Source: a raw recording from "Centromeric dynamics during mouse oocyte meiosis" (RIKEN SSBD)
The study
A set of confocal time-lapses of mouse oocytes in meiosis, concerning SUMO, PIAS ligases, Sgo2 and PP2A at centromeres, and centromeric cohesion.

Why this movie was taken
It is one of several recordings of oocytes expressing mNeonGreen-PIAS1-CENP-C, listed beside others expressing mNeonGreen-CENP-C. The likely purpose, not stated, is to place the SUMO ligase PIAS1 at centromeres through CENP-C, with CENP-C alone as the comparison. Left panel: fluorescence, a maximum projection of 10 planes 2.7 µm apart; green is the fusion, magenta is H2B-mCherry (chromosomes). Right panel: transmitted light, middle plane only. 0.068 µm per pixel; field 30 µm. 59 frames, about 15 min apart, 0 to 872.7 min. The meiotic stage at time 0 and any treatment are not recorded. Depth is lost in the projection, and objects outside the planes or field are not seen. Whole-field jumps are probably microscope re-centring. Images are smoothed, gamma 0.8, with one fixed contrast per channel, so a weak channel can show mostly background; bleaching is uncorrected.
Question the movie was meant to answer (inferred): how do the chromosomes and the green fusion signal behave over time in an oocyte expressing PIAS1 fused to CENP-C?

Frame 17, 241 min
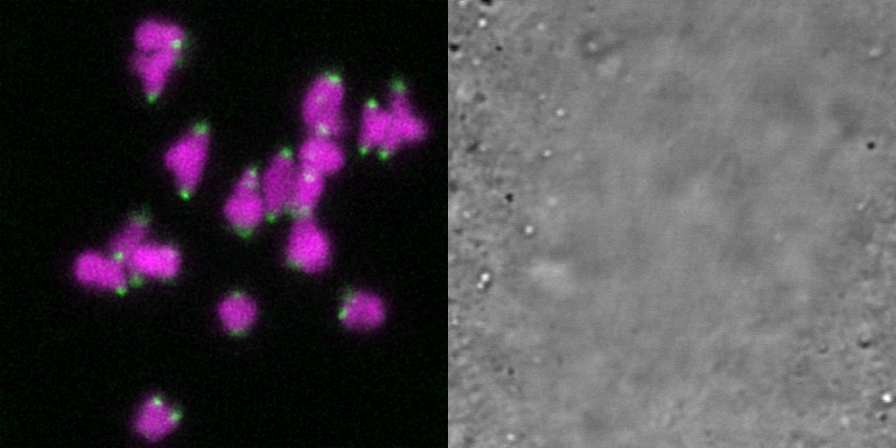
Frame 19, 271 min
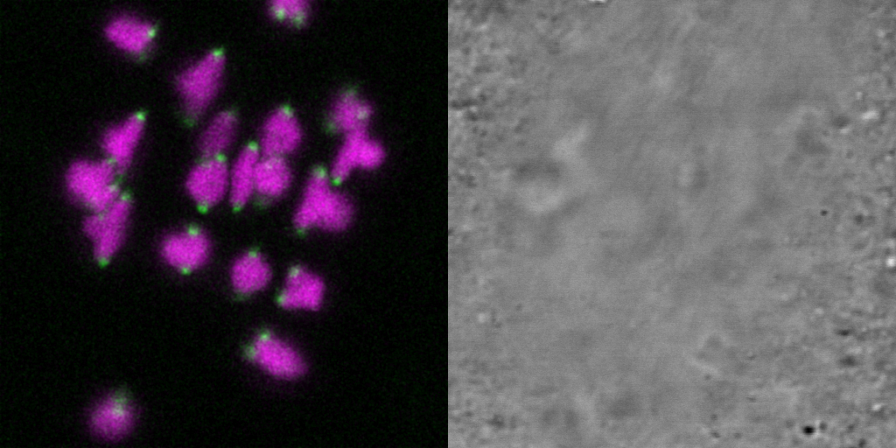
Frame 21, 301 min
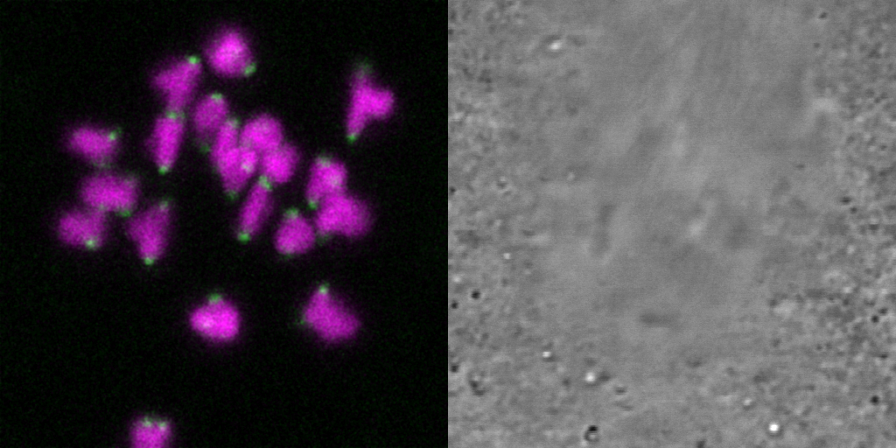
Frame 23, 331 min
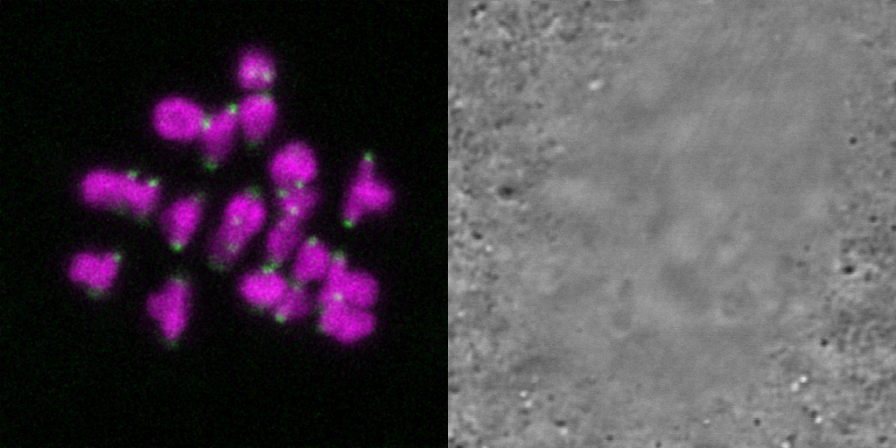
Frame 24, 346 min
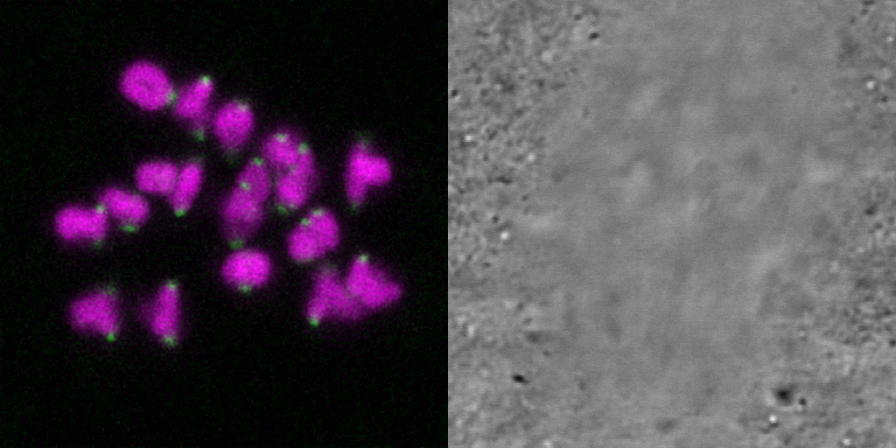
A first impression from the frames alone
Bivalents gain and lose side-by-side order for hours, and anaphase starts from a still-wide array. Seen: rows form near 226, 256, 286 and 376 min and each loosens within one or two frames. The array is still about 23 µm wide at 436 min, yet anaphase figures are present by 466 min. Known: mouse oocytes correct many attachments before a stable plate, and their checkpoint tolerates some misalignment. Inference: kinetochore-microtubule attachments, or the forces that position bivalents, stay unstable, and the checkpoint is satisfied or bypassed before a compact plate exists. One possible cause is excess SUMO ligase disturbing Aurora B/C or PP2A balance at centromeres. A second PIAS1-CENP-C oocyte was reported as more compact, so variation between oocytes is a strong alternative.

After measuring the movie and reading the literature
Wide chromosome array may be plate seen end-on
In one mouse egg the chromosome pairs stayed scattered for several hours, but the 'still wide' array just before they separated looks mostly like a flat plate turned nearly face-on to the camera, although it is a few micrometres wider than in the other eggs and no depth data are available to prove it.

What cannot be settled comes first. The finding turns on whether the last array before anaphase is a disordered cloud or a plate seen along the spindle axis, and that needs depth or a spindle label; this maximum projection has neither. A transmitted-light focus score, my substitute, did not help: 9 of 19 and 6 of 19 bivalents scored as in focus at 436 and 451 min, fewer than at 376-421 min, though higher background confounds it.

A mouse oocyte first places its bivalents on a belt round the spindle, then stretches and aligns them at the equator (PMC12457643). Here the array is indeed 23.1 µm wide at 436 min, with anaphase figures by 466 min. Yet in both frames before anaphase the bivalents are rounded and their two centromeres nearly overlie each other, 1.1 and 1.5 µm apart in projection against 2.1-4.0 µm between 226 and 391 min, and about ten appear as rings in one optical plane at 436 min. That is how a plate looks from near the pole. At 451 min the view is tilted rather than exact. Two of 4 other oocytes that reach anaphase look clearly near face-on before it, one is oblique and one side-on. The control L17 goes from side-on to near face-on and back, so projection alone can make a plate seem to widen. The separation measure is imperfect: L17's face-on frames give 1.8-2.2 µm. And this array is 3-4 µm wider than the other four, which tilt does not explain.

The earlier scatter is real in part. In 7 of 14 frames from 181 to 376 min, bivalents spread at least as far along the stretching axis as across it while their centromeres are well separated in the image plane, which a face-on disc should not give; in four more, tilt is not excluded. Control L21 also scatters until at least 241 min and is compact by 286 min, so the behaviour is not specific to PIAS1; none of the 5 others does so as late as 376 min. Of the 4 named rows only one exceeds random orientation, and none after correction.

Seen: shapes, distances, projected spread. Untested: spindle turning, attachments, checkpoint and any role of PIAS1, for which 2 of 3 PIAS1 oocytes resemble controls in final width and no ligase-dead control exists. Lagging chromosomes follow, so a few unaligned bivalents remain possible; tolerance of rare ones is already in print (PMC3898714). I put 0.75 on a near face-on plate in this one oocyte. The source paper was not found.

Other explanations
A. Checkpoint satisfied or bypassed with several bivalents off the plate. For: scatter at 361-376 min, 75-105 min before anaphase figures; wider array; low TL score; lagging chromosomes at 497-542 min. Against: round bivalents and short pair separations at f30-31; no Mad2, microtubule or APC/C readout. About 0.2.
B. PIAS1 at centromeres delays congression or widens the plate. For: the main movie is latest and widest of 6. Against: 2 of 3 PIAS1 oocytes (L5, L28) are close to the controls in final width; 1 of 3 controls (L21) also scatters widely (hull 20-24 µm at 150-241 min, compact by 286); no ligase-dead control. About 0.2.
C. A constant compact plate that only tilts throughout. Against: 7 of 14 frames with both in-plane pairs and spread along the axis; but 4 further scattered frames cannot exclude tilt. About 0.05.
D. Rows gained and lost as discrete events. Against: 1 of 4 named rows exceeds random, none after correction. About 0.1.
E. Variation between oocytes, expression level or imaging load. Compatible with everything; not separable at n=3 and 3.

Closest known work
Nearest opened: PMC12457643 (passages). Prometaphase belt, then stretching and alignment at the equator; inner bivalents stretch earlier than outer; reduced Kif11 leaves outer ones unstretched, with misalignment and delayed or blocked anaphase. Same: stretched central and rounder outer bivalents, late alignment. Differs: Kif11 dose, spindle label, 3D; no PIAS1.
PMC3898714 (opened, passages): many bivalents need rounds of error correction, and meiosis I is little affected by rare misaligned bivalents. Same tolerance as the first reader invoked; differs in TEV/Rec8 and Mlh1 experiments.
PMC11496499 (opened, passages): Aurora-B SUMO-site mutants misalign chromosomes in mouse oocytes; a substrate mutation, not PIAS1 tethering.
PMC5222697 (abstract only): GEI-17/PIAS in C. elegans oocyte congression.
Left as new: nothing demonstrated; only the untested possibility that centromere-tethered PIAS1 slows alignment.

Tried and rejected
Failed script. Watershed merges touching bivalents, so counts and lengths are approximate. First spot pairing gave no pairs for most L5 frames and was replaced; pairs may be sisters or neighbours, and faded spots are weak. TL focus score went against the face-on reading and is confounded by background; kept as contrary evidence, not discarded. Order parameter S too noisy for timing rows. L25 and L8 not opened; black frames in L6, L17, L21 and L28 skipped, including L28 f10-14 and L21 f18, 19, 21, so their timing of alignment is incomplete. Output for some controls in a check was truncated; those values were not used.

